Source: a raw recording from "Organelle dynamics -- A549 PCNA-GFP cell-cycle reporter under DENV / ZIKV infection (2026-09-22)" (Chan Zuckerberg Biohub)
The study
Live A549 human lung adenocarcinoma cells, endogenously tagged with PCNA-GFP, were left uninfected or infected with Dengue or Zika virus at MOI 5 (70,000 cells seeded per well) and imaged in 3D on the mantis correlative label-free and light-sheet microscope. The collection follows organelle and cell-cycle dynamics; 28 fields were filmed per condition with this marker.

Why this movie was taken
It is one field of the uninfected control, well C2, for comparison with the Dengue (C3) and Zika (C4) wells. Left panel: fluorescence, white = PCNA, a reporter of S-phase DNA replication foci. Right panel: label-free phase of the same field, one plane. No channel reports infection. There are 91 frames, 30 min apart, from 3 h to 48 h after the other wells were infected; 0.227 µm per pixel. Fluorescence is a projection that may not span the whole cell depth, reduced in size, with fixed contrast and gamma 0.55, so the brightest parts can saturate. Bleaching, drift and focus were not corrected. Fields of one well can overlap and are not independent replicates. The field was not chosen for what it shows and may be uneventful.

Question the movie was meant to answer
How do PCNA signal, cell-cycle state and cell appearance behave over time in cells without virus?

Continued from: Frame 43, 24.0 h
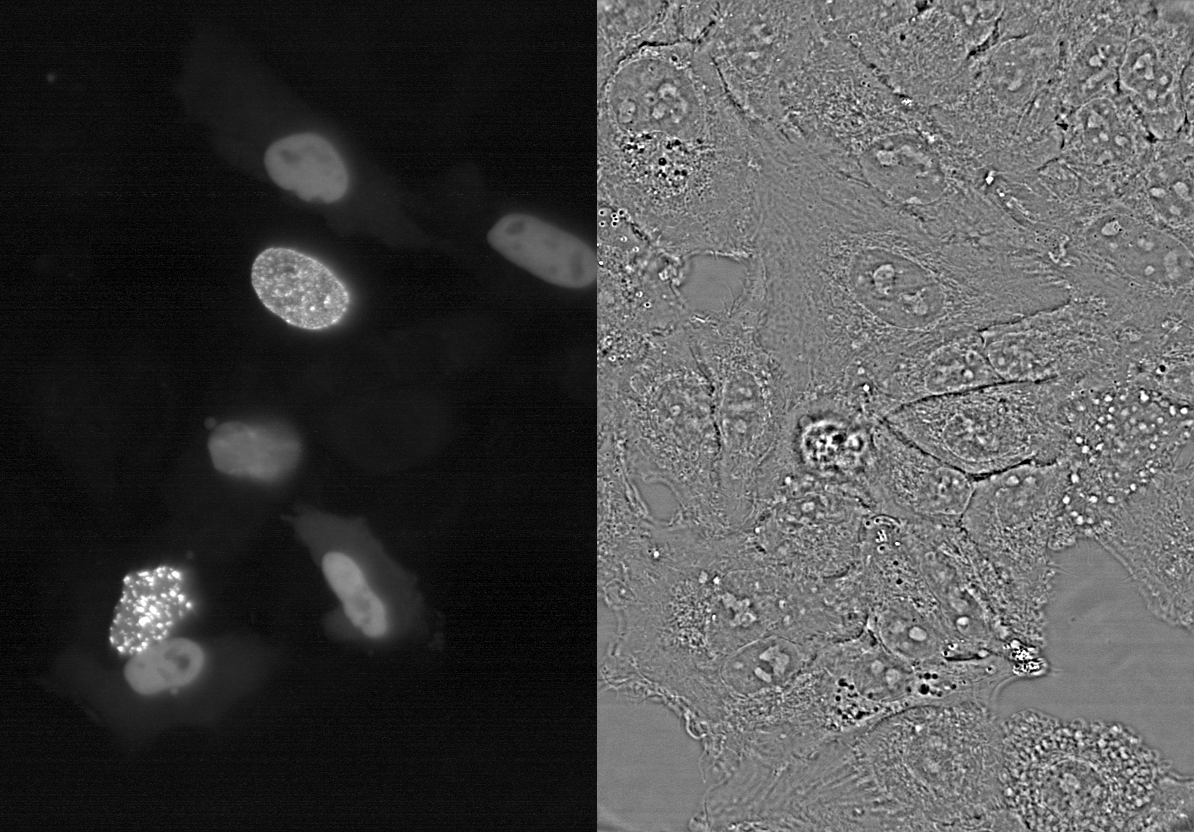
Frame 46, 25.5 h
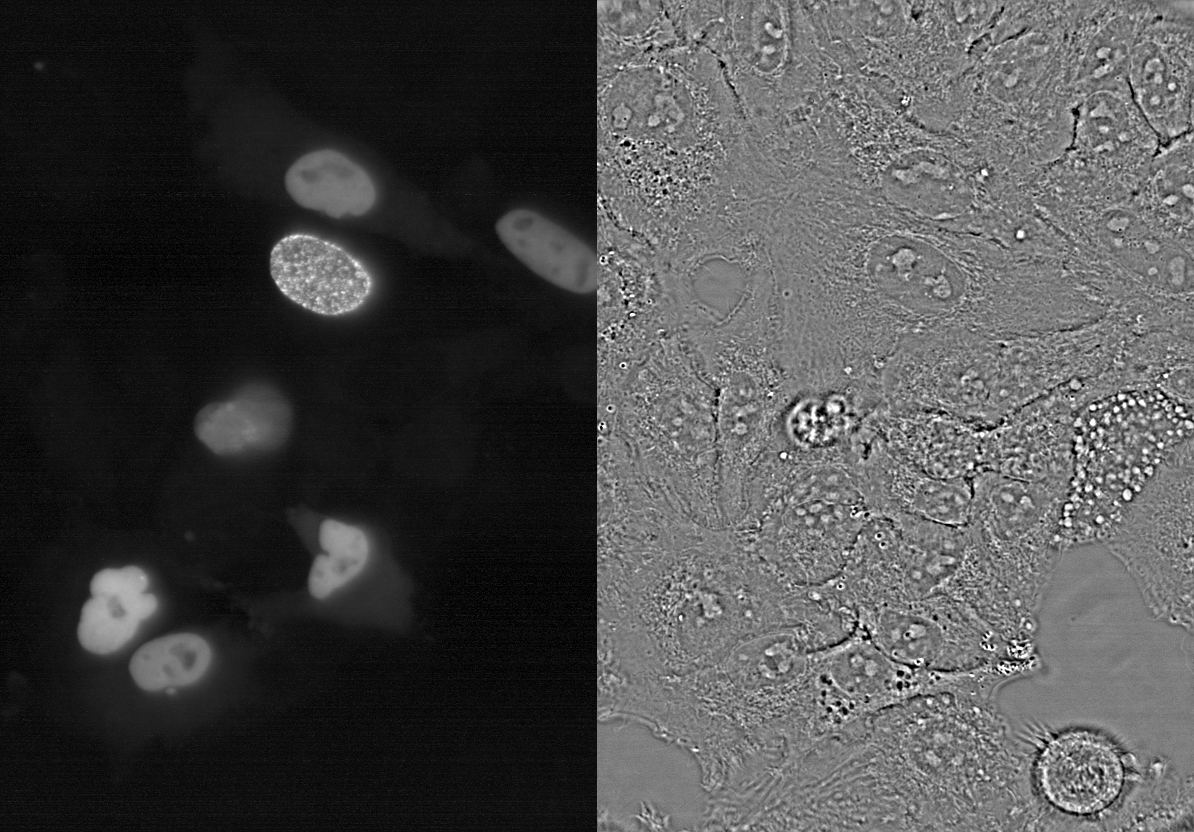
The lobed nucleus finishes S phase after about 17.5 h, so its long replication was slow but did complete. Its large late-S clusters are gone within 30 min, and PCNA released from DNA now fills the nucleoplasm smoothly around a nucleolus. A few tiny edge foci remain through 25.5 h, perhaps the last replicating heterochromatin or repair sites, so it is in G2 or just entering it. The upper-left nucleus, about 12.5 h into S, keeps a bright rim and dense foci but has not broken into clusters; its stronger internal foci have become less prominent.

A weakly labelled cell beside the dying one rounds at 24.5 h, with faint PCNA throughout, and is two daughters by 25 h that are flattening at 25.5 h. The granule-rich cell at the bottom rounds at 25 h on retraction fibres, probably entering mitosis, though no plate is resolved and detachment remains possible.

One 16.5 h daughter's nucleus bends and indents, probably under cytoskeletal force as the cell changes shape; all four tagged daughters still lack foci.

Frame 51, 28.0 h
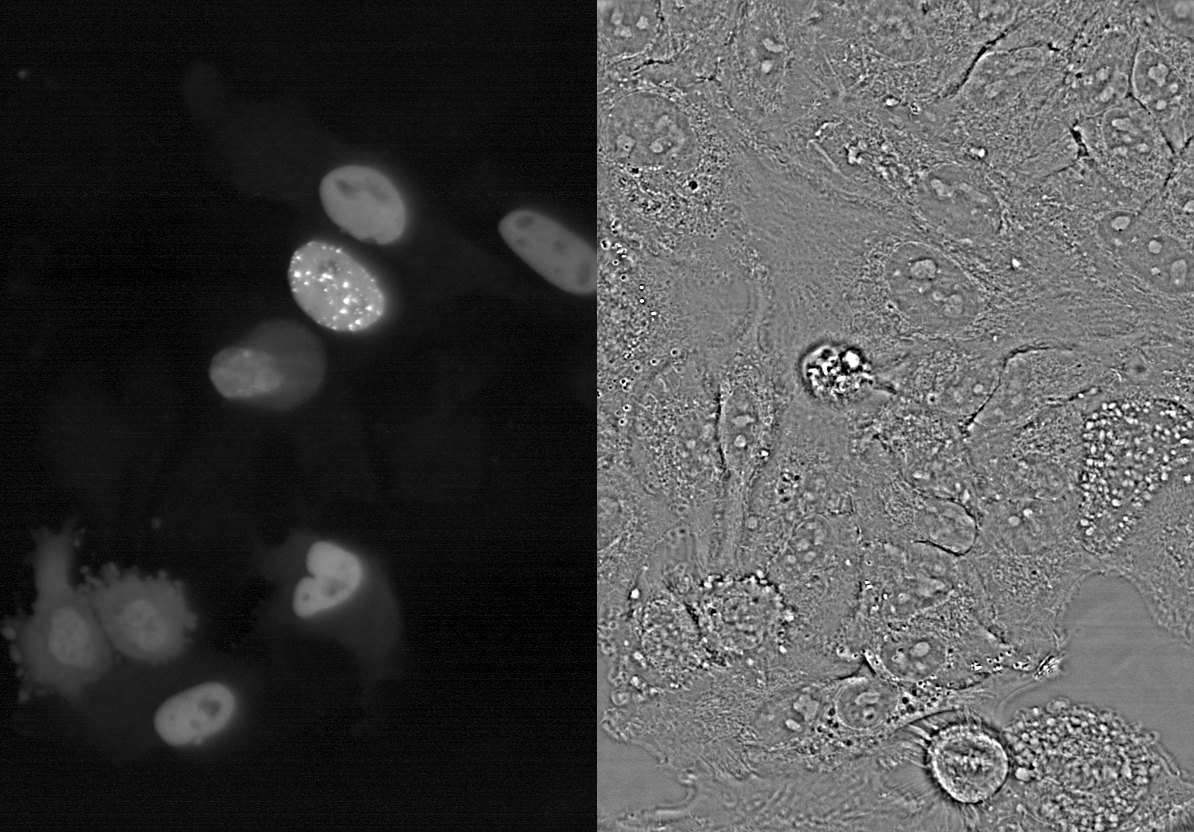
The lobed nucleus was in G2 and now completes mitosis, roughly 3 h after its late-S clusters vanished. Its PCNA becomes grainy at 27 h, probably as condensing prophase chromosomes exclude it. By 27.5 h the envelope has broken down and PCNA fills a rounded cell, except along a thin metaphase plate. Two blebbing daughters follow at 28 h, already concentrating PCNA in their nuclei. G2 is thus about as long as in the other two cells, despite a 17.5 h S phase, so the slowness was largely confined to replication.

The upper-left nucleus moves through late S: its dense foci coarsen into clusters by 27–27.5 h, then only scattered foci remain over diffuse PCNA, so replication is nearly complete after about 15 h.

The granule-rich bottom cell becomes two blebbing bodies at 26 h and re-spreads, supporting division. Its neighbour rounds with a plate by 28 h.

The dying cell again shows a PCNA-containing sphere, so the earlier collapse was not final. The four older daughters still lack foci.

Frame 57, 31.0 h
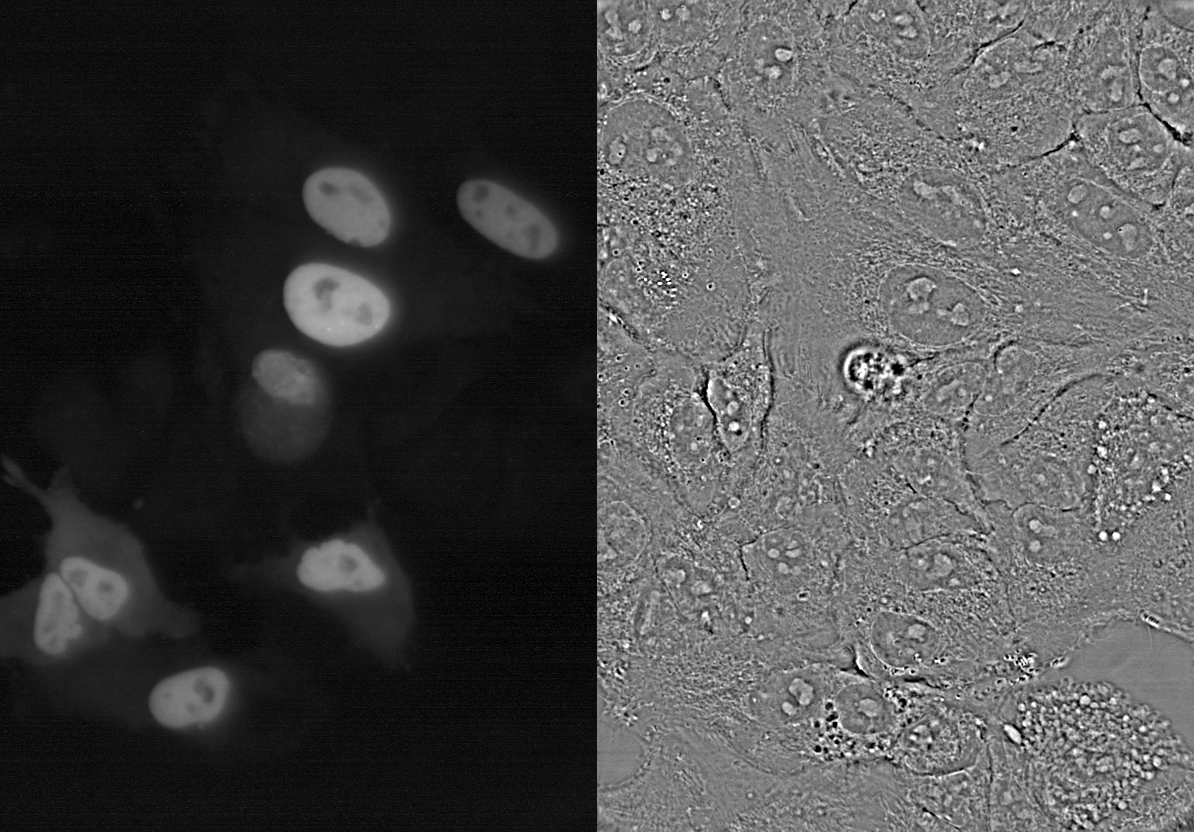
The upper-left nucleus finishes S phase and is now in G2. Its scattered late-S foci disappear between 28 and 28.5 h, about 15.5 h after foci first appeared, and the released PCNA fills the nucleoplasm around dark nucleoli. At most a few faint specks remain. The nucleus is still intact 2.5 h later, so it has not outlasted the 3–4 h G2 of the other cells.

The 28 h daughters settle into early G1: blebbing subsides as they spread, and their nuclei, pressed side by side, stand out increasingly from the cytoplasm, fitting PCNA import plus flattening. The indented 16.5 h daughter's nucleus keeps changing shape, but it and the other three older daughters lack foci, the older pair 18.5 h after division.

The bottom cell with the plate becomes two bodies at 28.5 h and re-spreads by 29 h, confirming mitosis. A PCNA-dark cell at the left edge rounds at 28.5 h and flattens within 30 min, probably also dividing.

The dying cell's sphere shrinks, then reappears on another side, so its bleb is dynamic and still retains some PCNA.

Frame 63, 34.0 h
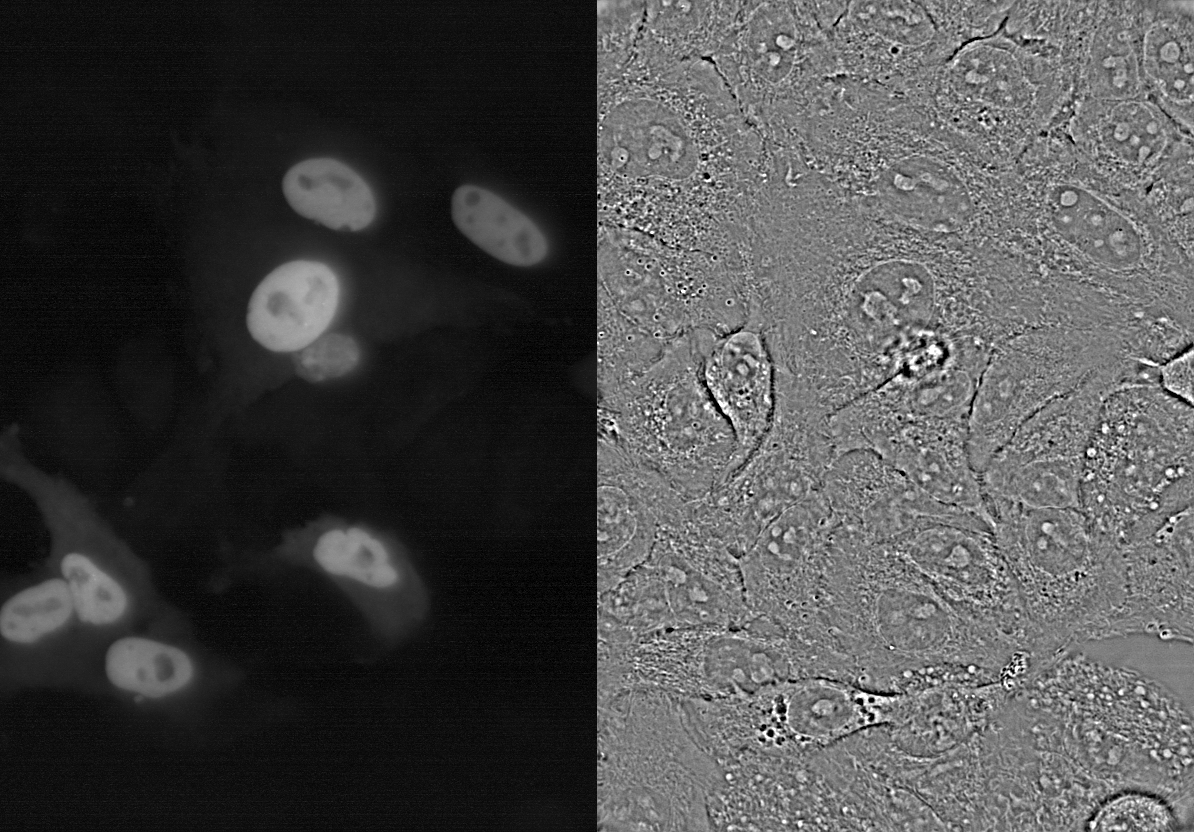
The upper-left cell now spends longer in G2 than the other three cells did: 5.5 h after its last S-phase clusters vanished, its nucleus is still intact, with smooth PCNA around its nucleoli. They entered mitosis after 3–4 h, so its delay could reflect a G2 checkpoint or ordinary variation. The nucleus turns within the cell, its nucleoli moving with it, probably under cytoskeletal force.

The dying cell shrinks further. Its clear sphere is largest at 31.5 h, fades, and is gone by 33.5 h; the remaining body is smaller, granular and ragged, but still holds PCNA. The bleb may have ruptured or been reabsorbed.

All six tagged daughters lack foci, the oldest 21.5 h after division, so they remain in G1 or have become quiescent, possibly through crowding. The 28 h pair stays in G1, one spread along a long protrusion. A PCNA-dark cell at the bottom edge contracts at 32 h and is blebbing by 32.5 h, probably after division, while the granule-rich cell beside it flattens into the remaining gap, its nucleus becoming visible. Two cells at the right and bottom edges look rounded at 34 h, perhaps entering mitosis.

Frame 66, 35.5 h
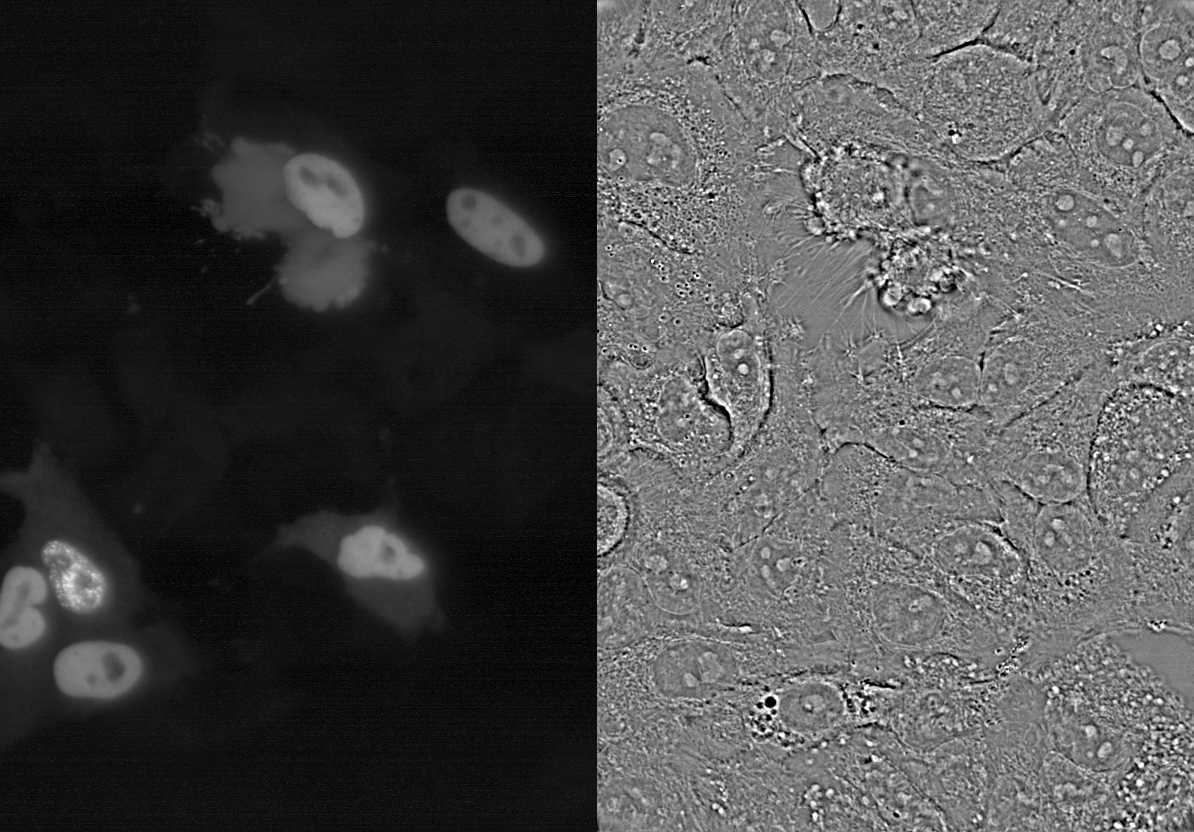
The upper-left cell ends its long G2 and divides, so its delay was not a permanent arrest. At 35 h it is probably in late prophase: the cell contracts to taut edges, its nucleoli fade in phase, nuclear PCNA turns grainy and dimmer, and cytoplasmic PCNA rises, suggesting the envelope is becoming permeable. By 35.5 h two similar blebbing bodies, edged by retraction fibres, hold diffuse PCNA, fitting fresh daughters that have not yet re-imported it; metaphase fell between frames. G2 lasted about 6.5 h, against 3–4 h in the other three cells. The dying remnant, intact at 35 h, is no longer distinguishable beside them; it may have been displaced or hidden.

One of the 28 h daughters, in the left-edge group, enters S phase only about 7 h after its birth: its bent nucleus is smooth at 34.5 h but filled with PCNA foci by 35 h. Its sister and the four older daughters lack foci, so time since division does not by itself decide which cell replicates next.

The rounded cell at the bottom edge blebs at 34.5 h and re-spreads, probably after division.

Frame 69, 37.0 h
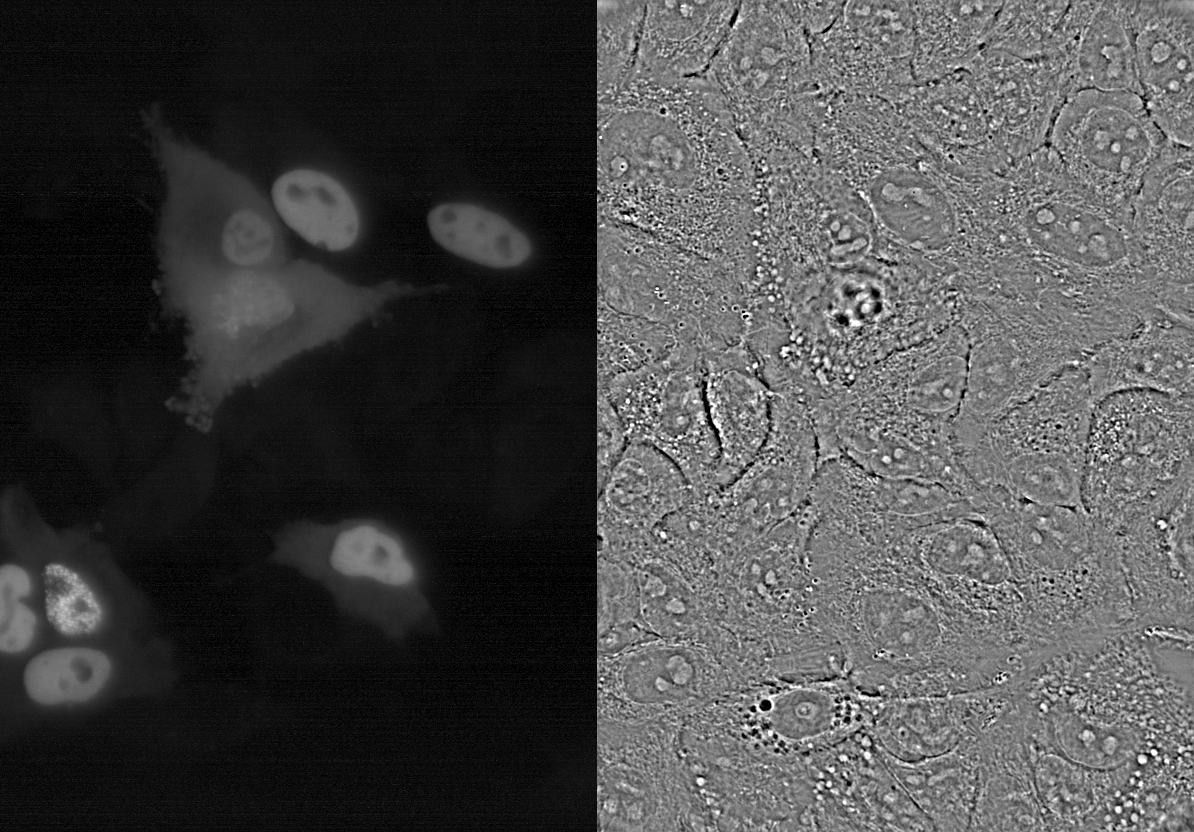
The daughters of the slow-G2 cell are re-entering interphase as early G1 cells, confirming that the 35.5 h pair came from mitosis. By 36 h they have flattened over the gap and each holds a nucleus with PCNA-poor, probably re-forming nucleoli. PCNA import looks incomplete: at 37 h the nuclei are only modestly brighter than the cytoplasm. The boundary between the cells is now hard to see, so overlap or failed cytokinesis remains possible.

A third PCNA-containing body beside the lower daughter's nucleus is probably the lost dying remnant, matching a vacuolated, refractile cluster in phase. It is banded at 36 h and breaks into grains by 37 h, so the daughter may have engulfed it and begun degrading it, though one lying on top would look similar.

The left-edge nucleus stays in S phase, its foci finer and denser; the other five older daughters lack foci. PCNA-dark cells at the top and left edge, round at 36 h, re-spread by 36.5 h, probably having divided.

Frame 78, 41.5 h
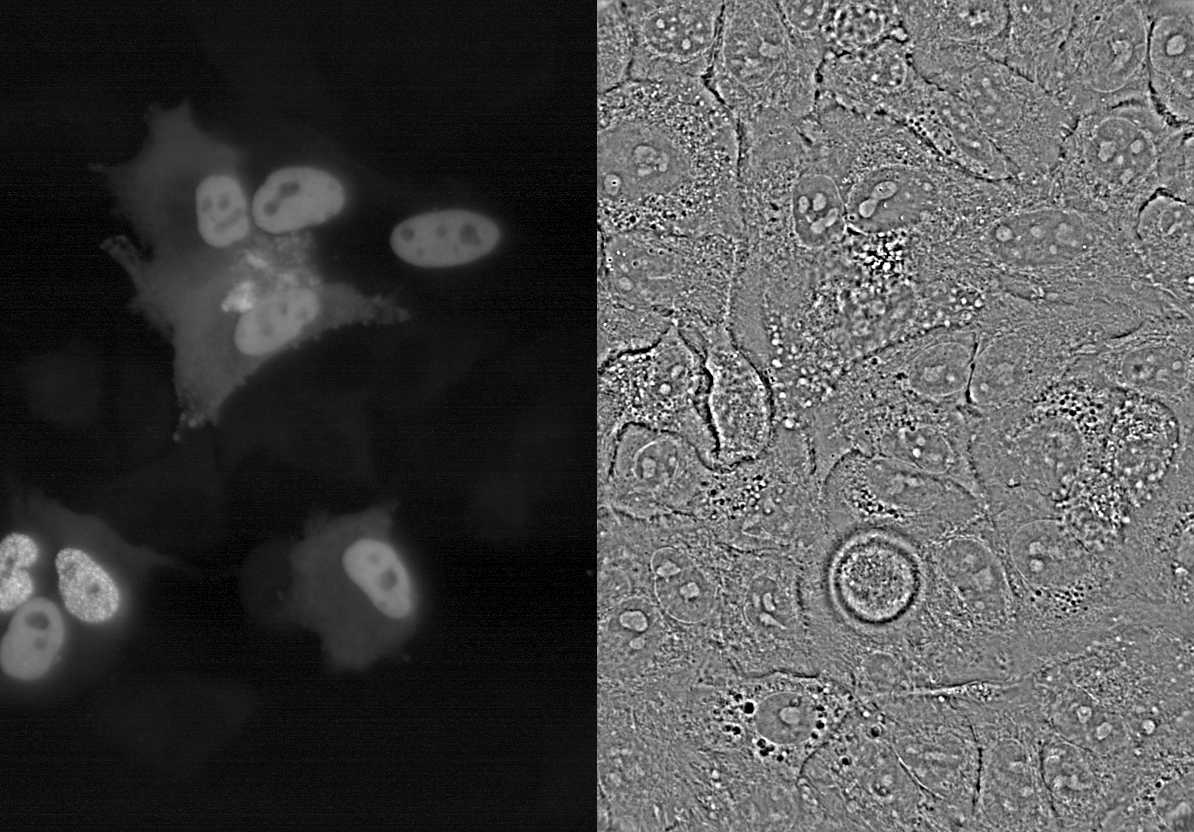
The second 28 h daughter enters S phase: its curved nucleus, at the left edge, is smooth at 38 h but full of PCNA foci by 38.5 h, about 10.5 h after birth and 3.5 h after its sister. The first remains in S after about 6.5 h, with dense foci still spread through its nucleus. The four older daughters, born at 12.5 and 16.5 h, lack foci.

The 35.5 h pair advances in G1. Both nuclei now stand out from the cytoplasm with clear nucleoli, fitting continued PCNA import. From about 40.5 h the cytoplasm around the lower nucleus is brighter than that around the upper one, which favours two touching or overlapping sisters, although the edge is soft and a binucleate cell of uneven thickness remains possible.

Beside their nuclei, the probable dying remnant breaks into irregular PCNA-containing clumps, whose peak brightens more than twofold between 37 and 40 h, while its vacuolated cluster disperses. This fits break-up after engulfment, but GFP is quenched in acidic degradative compartments [PMC11864615], so the brightening suggests that most is not yet in acidic lysosomes.

A faintly labelled cell near the right edge rounds at 38 h, is two daughters at 38.5 h and is re-spreading by 39 h. Another rounds at 41 h and remains round, probably entering mitosis.

